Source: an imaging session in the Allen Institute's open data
# Primary visual cortex falls quiet while a mouse drinks

A mouse notices that a picture has changed, stops running, licks a spout and gets a drop of water. About 0.4 s later the same picture flashes again. The eye is open, yet the excitatory cells in the upper layers of primary visual cortex (V1) barely answer: their response is 14% of its usual size. Two flashes later the response is back. In a higher visual area recorded at the same moment, total activity holds steady, because other cells become active as the picture-driven ones fade.

That pause belongs to a broader pattern in which the response to a well-known picture depends heavily on what the animal is doing and what it has recently seen. All measurements below come from one session in one mouse.

## The circuit and the experiment

V1 receives the main visual input from the thalamus and passes it to a ring of higher areas. Three were recorded here: the lateral area (LM), which is closest to V1 in the hierarchy, the anterolateral area (AL), and the anteromedial area (AM), which lies near the top. Excitatory neurons carrying the calcium indicator GCaMP6f were imaged about 11 times a second in all four areas. Each area was sampled at two depths, near 175 and 270 µm, corresponding roughly to layer 2/3 and its border with layer 4. There were 745 cells, a few probably dendrites or duplicates: 264 in V1, 175 in LM, 127 in AL and 179 in AM.

The mouse, a 111-day-old female, was head-fixed on a running disc and watched one of eight natural pictures flash for 0.25 s every 0.75 s. She earned water by licking when the picture changed. She knew the pictures from nine earlier sessions, but this was the first session in which flashes were occasionally left out, 174 times in all. Five minutes of grey screen came before and after the hour of task, and ten showings of a 30-second film ended the session.

She ran for most of the task, at a median of 21 cm/s, and braked to lick. She also licked prematurely hundreds of times, which gives many stops without water for comparison. She caught 91% of changes in the first 43 minutes and 23% afterwards.

Unless fluorescence is named, activity means calcium events, which probably reflect bursts more than single spikes. Population responses give each cell equal weight. An "ordinary flash" is a well-repeated showing of the same picture with no licking nearby. Ranges and error bars are 95% confidence intervals across trials.

## 1. V1 skips a flash during drinking

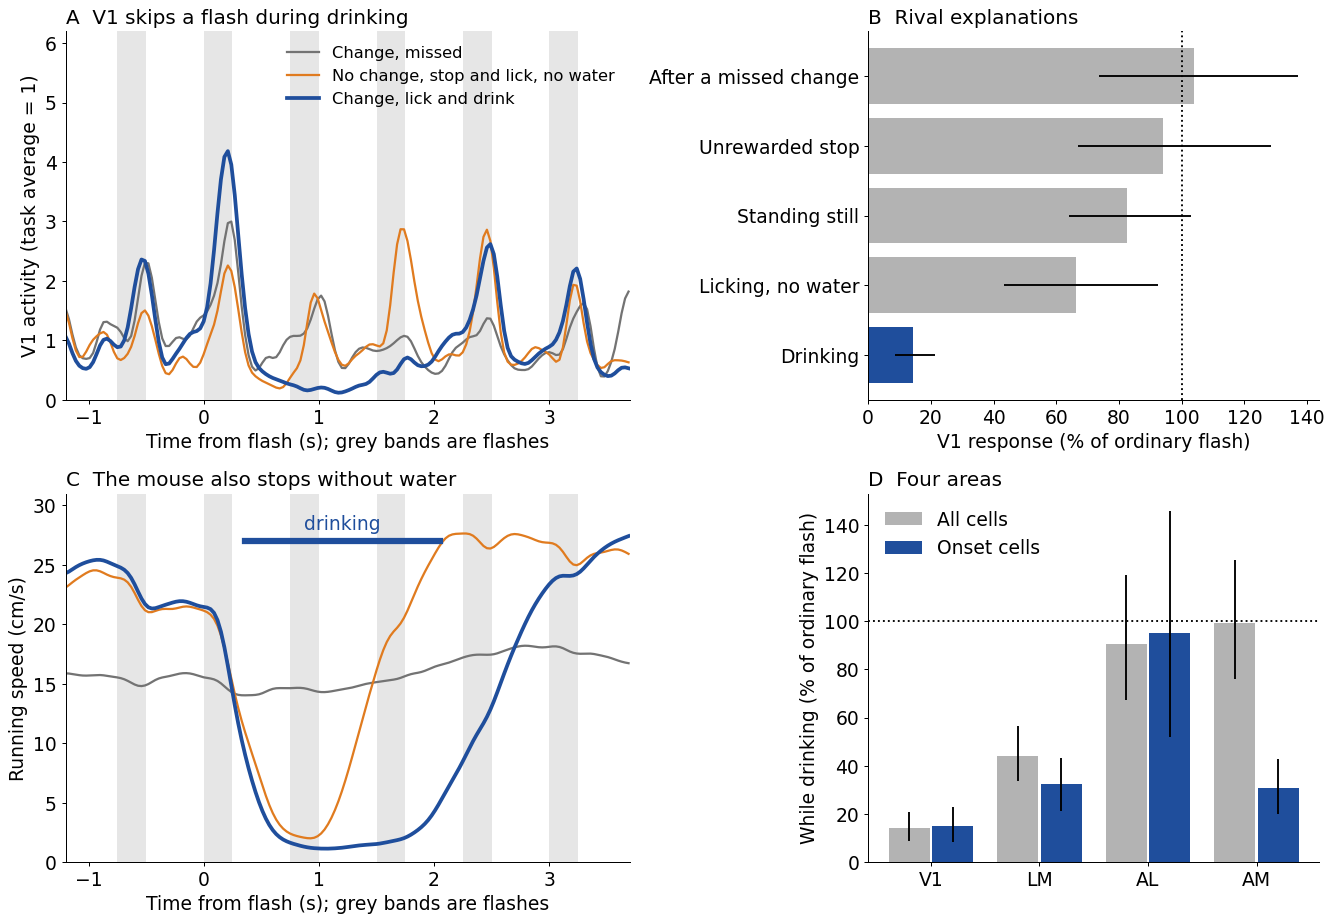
Water arrived a median of 0.36 s after a detected change, and the mouse went on licking for another 1.7 s. V1 activity sank far below its average as she stopped, and stayed there for about a second (panel A). The first flash in this period evoked 14% of the ordinary response (range 9–21%, 138 flashes). The second evoked 42%. The third, which came as the mouse set off again, overshot to 162%, much as happened when she restarted after a stop without water.

On 75% of those first flashes, not one of the 264 V1 cells produced an event, compared with 18% of ordinary flashes. The loss was similar at both depths and throughout the hour. It also reached the neuropil, the mesh of axons and dendrites between the cell bodies, whose usual rise with each flash disappeared.

Several simple explanations fall short (panels B and C). Fatigue after the strong response to the change is not enough, since cells that had stayed silent at the change were equally suppressed, to 12%. After a missed change the next flash evoked a full response, 104%. A brief stop is not enough either. When the mouse braked and licked in error, V1 at first dipped just as deeply, but the next flash evoked 94%. The brain shifted sideways about as much during those shorter stops as during drinking, which argues against a movement artefact. Eyelid opening and pupil diameter during drinking were within about 1% of their earlier values.

Stillness and licking do contribute. Standing still left 83% of the response in events, and 50–60% in fluorescence. Bouts of licking without water left about two thirds. Neither came near the effect of drinking on response size. Information about the picture is a different matter. V1 activity identified which of the eight pictures was showing on 58% of ordinary flashes and 22% of drinking flashes, where chance is 12.5%. But it did almost as badly, 25%, when the mouse stood idle late in the session.

Electrical recordings from other mice in this task also find that suppression dominates V1 around reward (Souza and colleagues, 2026, Frontiers in Behavioral Neuroscience). There it was concentrated in layer 4 and in presumed inhibitory neurons. Here even cells that are normally active between flashes fell to 27%. The cause is unknown, but my guess is a broad loss of drive, perhaps from the thalamus. This session cannot separate reward itself from the longer stop, sustained licking and swallowing that accompany it.

## 2. In AM, other cells take over

The pause weakened up the hierarchy (panel D). On the first drinking flash, the whole population retained 44% of its ordinary activity in LM, 91% in AL and 99% in AM. AL dropped in the grey interval that followed, however, so over the full flash cycle it kept about 70%. Only AM held its level.

AM's steady total hides an exchange. Its cells that normally respond to picture onset dropped to about a third, much like those of LM. Meanwhile 21 of the 179 AM cells became significantly more active during drinking, and on that flash they supplied about half of the area's activity. Such cells numbered 9 in LM, 4 in AL and none in V1. Fluorescence gave a similar contrast, with 18 in AM and again none in V1. AL's few onset cells showed no detectable loss, but its cells that respond after the picture ends fell to 35%.

The recruited AM cells should not be called reward cells. Most did not follow the flashes. As a group they were nearly as active during unrewarded stops, and about half as active when the mouse simply stood still. One exceptionally active cell shows how picture and action can mix. It brightened by more than half on 85% of detected changes and 46% of premature licks, but on only 10% of missed changes and 7% of flashes that drew no lick. It also favoured one picture.

The study cited above found a matching gradient: 86% of reward-modulated neurons were suppressed in V1, against 51% in AM. A plausible explanation is that AM loses much of its visual input during the pause but receives enough input about stopping and licking to stay active.

## 3. AM answers each picture with a second, later wave

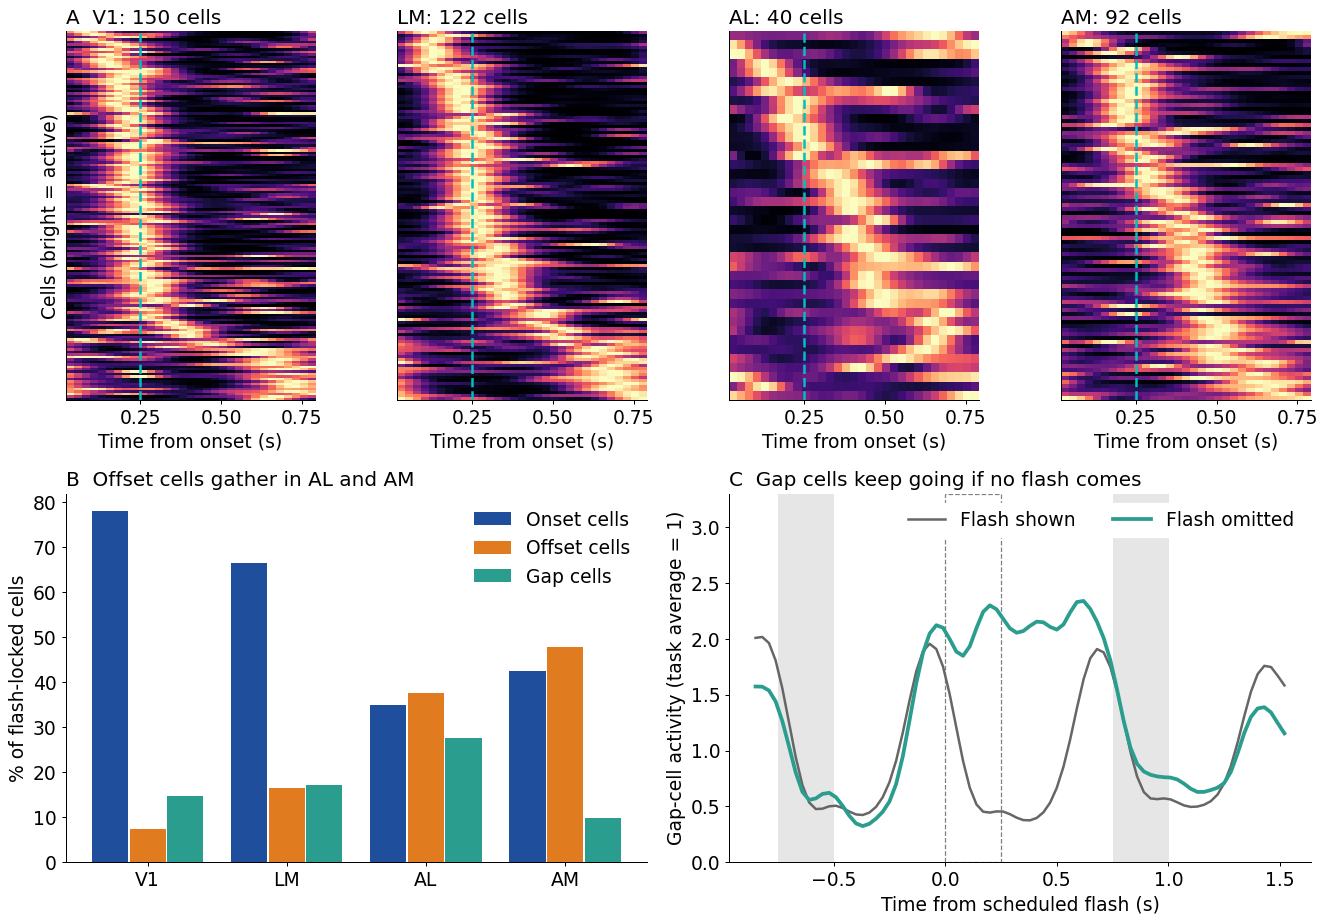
On ordinary flashes, activity was locked to the flash cycle in 404 cells, or 54%. Panel A orders them by their timing in half of the trials and shows the other half; the dashed line marks the end of the picture. They can be divided into three groups. Onset cells peak within about a third of a second of the picture's appearance. Offset cells peak roughly 0.1–0.3 s after it disappears. Gap cells peak late in the grey interval. The assignment agreed between halves of the data for 86% of cells.

The mixture differed sharply between areas (panel B). Offset cells made up 7% of flash-locked cells in V1, 16% in LM, 38% in AL and 48% in AM. AM was not simply a slow copy of V1. Its onset cells peaked at a median of 0.23 s, the same as V1's. Its offset cells formed a second wave at about 0.46 s, following the picture's disappearance by nearly the same delay.

The second wave needs a picture, since it vanished when a flash was omitted. It does not need locomotion, since it kept 83% of its size when the mouse stood still. It also carries content: 77% of offset cells distinguished among the pictures, the same proportion as among onset cells.

AL and AM are usually grouped with the areas concerned with motion, and a preference for sudden changes in either direction would suit that role. Rebound from inhibition could also produce the second wave. Because every flash had the same duration, a true offset response cannot be told from a response with a fixed long delay.

## 4. Gap cells carry on through the first omissions the mouse ever saw

The 63 gap cells, 8% of all cells, behave like a negative of the stimulus. Their activity climbs during the grey interval to nearly twice their task average, and the next flash cuts it to 0.4 times that average. When the flash was omitted, they stayed up, at 2.2 times their average, until a picture returned (panel C). They gave no distinct burst at the moment the picture was due.

This behaviour needed little or no experience of omissions. The level was 2.0 over the first 20 omissions of the mouse's life and 2.3 over the rest, with no significant trend. It was about half as high on the 25 omissions when she was not running.

Gap cells do not merely like a grey screen. During the five minutes of grey after the task they ran at only about their task average. Their activity instead depends on the picture that has just gone, most clearly in V1 and LM. On independent trials it was about four times greater after a cell's preferred picture than after the others, and the preference held in 50 of the 63 cells. The grey interval therefore contains a trace of the last picture. A slow rebound from picture-specific suppression, something like an afterimage, would explain this without any prediction of the next flash.

One population did more than hold its level. In the deeper V1 plane, activity doubled late in an omission compared with the end of a normal gap, and cells outside the gap group joined in. No other plane showed a significant rise in both events and fluorescence. There was no firm evidence that this ramp grew over the hour.

These results agree with electrical recordings in which visual cortical neurons ramp straight through an omission without marking its time (Nitzan and Buzsáki, 2025, Science Advances). Ramping between familiar pictures is best known in VIP inhibitory neurons and was reported to be rare in excitatory cells (Garrett and colleagues, 2020, eLife). Here an excitatory minority does it, and does so selectively.

## 5. The response to change fades before the mouse gives up

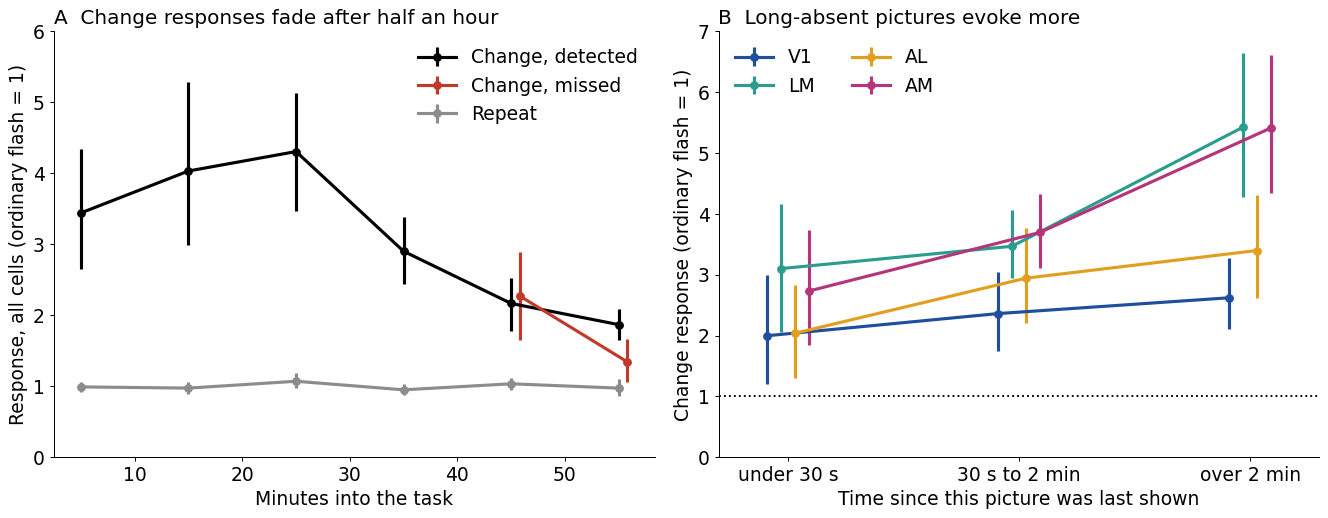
A changed picture evoked much more activity than a repeated one, most of all in LM and AM. During the first half hour, detected changes evoked 2.9 times the ordinary response in V1, 5.1 times in LM, 3.2 in AL and 5.3 in AM. In the last 20 minutes the four areas had converged on 1.8–2.3 times, even counting only changes that the mouse still caught. Across all cells the ratio fell from 3.9 to 2.1 (panel A). It was already down to 2.9 between minutes 30 and 40, while she was still catching nearly nine changes in ten. Changes came twice as often by then, which may explain part of that early drop.

The decline over the hour in V1, LM and AM survived allowance for running, pupil size and recent picture history. Event responses to repeats stayed level, and the film later drove the cells strongly, so a failing recording is an unlikely explanation. Fluorescence gives a less tidy answer, however. There, change responses fell by 32–41%, but repeat responses also fell, by 10–20% in V1 and about 30% or more elsewhere. By that measure much of the fading is general, and no area shows clearly that it is specific to changes.

This slow decline can pass for a signal of perception. Over the whole session V1 responded more to detected than to missed changes, 2.4 against 1.7 times the ordinary response. But most misses came late, and with time and behavioural state accounted for, V1 showed no difference. A difference remained in AM, and in fluorescence also in LM and AL. It may reflect the decision or just the braking and licking that follow.

One guess is that motivation amplifies the response to change, and that the amplification wanes as thirst is satisfied. Habituation accumulating over the hour would look much the same.

## 6. Cells recover from a picture over seconds and over minutes

Adaptation to a repeated picture was complete within a few flashes. From the fifth showing to beyond the fortieth, the population response stayed within about 6% of one level. Yet a single omission, which lengthens the grey interval from 0.5 to 1.25 s, raised the next response by about 65% in V1 and LM and 38% in AM.

The mouse often treated that returning picture as a change. While engaged in the task she licked at 42% of flashes that followed an omission, against 16% of comparable repeats. She licked at only 8% of the omissions themselves. This is the pattern expected if the decision reads the recovery of depressed synapses, as proposed for this task by Hu and colleagues (2021, PLoS Computational Biology).

Less expected was a far slower memory (panel B). Among changes detected in the engaged period, a picture last seen under 30 s earlier evoked 2.7 times the ordinary response in AM. One absent for over two minutes evoked 5.4 times. LM rose from 3.1 to 5.4, AL from 2.0 to 3.4 and V1 from 2.0 to 2.6. These figures somewhat overstate the effect, because long absences tended to come early.

Across all cells and changes, each doubling of the absence added about 8% to the response, after allowing for picture, outcome and time in the session (p = 0.003 against shuffles). The effect was significant in AM by both measures and in LM by fluorescence. V1 and AL leaned the same way, and AM's effect was not reliably larger than V1's. Even for well-learned pictures, then, AM at least retains a trace of how recently each appeared, and it outlasts the showing of other pictures. Slow recovery from adaptation is a possible mechanism.

## 7. A film drives V1 nearly three times harder than the task

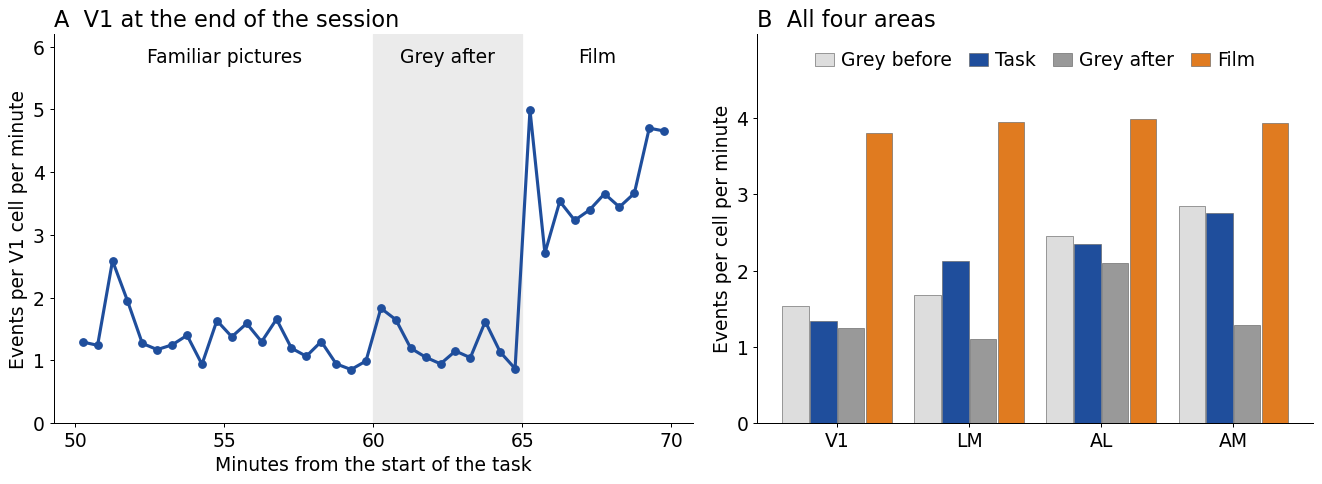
V1 cells averaged 1.3 events per minute during the task and almost the same during the grey screen that followed. The familiar pictures mainly determined when V1's few events occurred and which cells produced them. LM and AM were about twice as active in the task as on that grey, even at matched running speed. But on the grey before the task, when the mouse mostly stood still, AM was as active as in the task.

The film lifted all four areas to nearly 4 events per minute, almost tripling V1's rate. Running does not explain this: during fast running alone, V1 produced 1.4 events per minute in the task and 3.7 in the film. V1's rate fell from about 5 on the first showing to 2.7 on the second, then climbed back.

Many apparently unresponsive cells proved to be visual. Of 250 cells that neither followed ordinary flashes nor distinguished the pictures, 113 responded repeatably to the film in events, and 173 did in fluorescence. Familiar pictures are known to evoke less activity than new ones in this task (Garrett and colleagues, 2020). But the film also moves, never pauses and contains many more scenes, so familiarity need not be the reason for the difference.

## What the session suggests

In this mouse the upper layers of visual cortex gave a sparse response to pictures they knew well, and its size depended strongly on circumstance. It grew when the picture had been away, and in V1 nearly vanished during drinking. The response to change shrank as the hour wore on. AM differed most from V1: it gave a second wave after each picture and remained active when the mouse stopped to drink. Each area was sampled at only one site, so some of these contrasts could reflect the part of the visual field that the site covered. Whether the mouse actually sees less during V1's pause is untested, because the task never changed the picture while she drank.

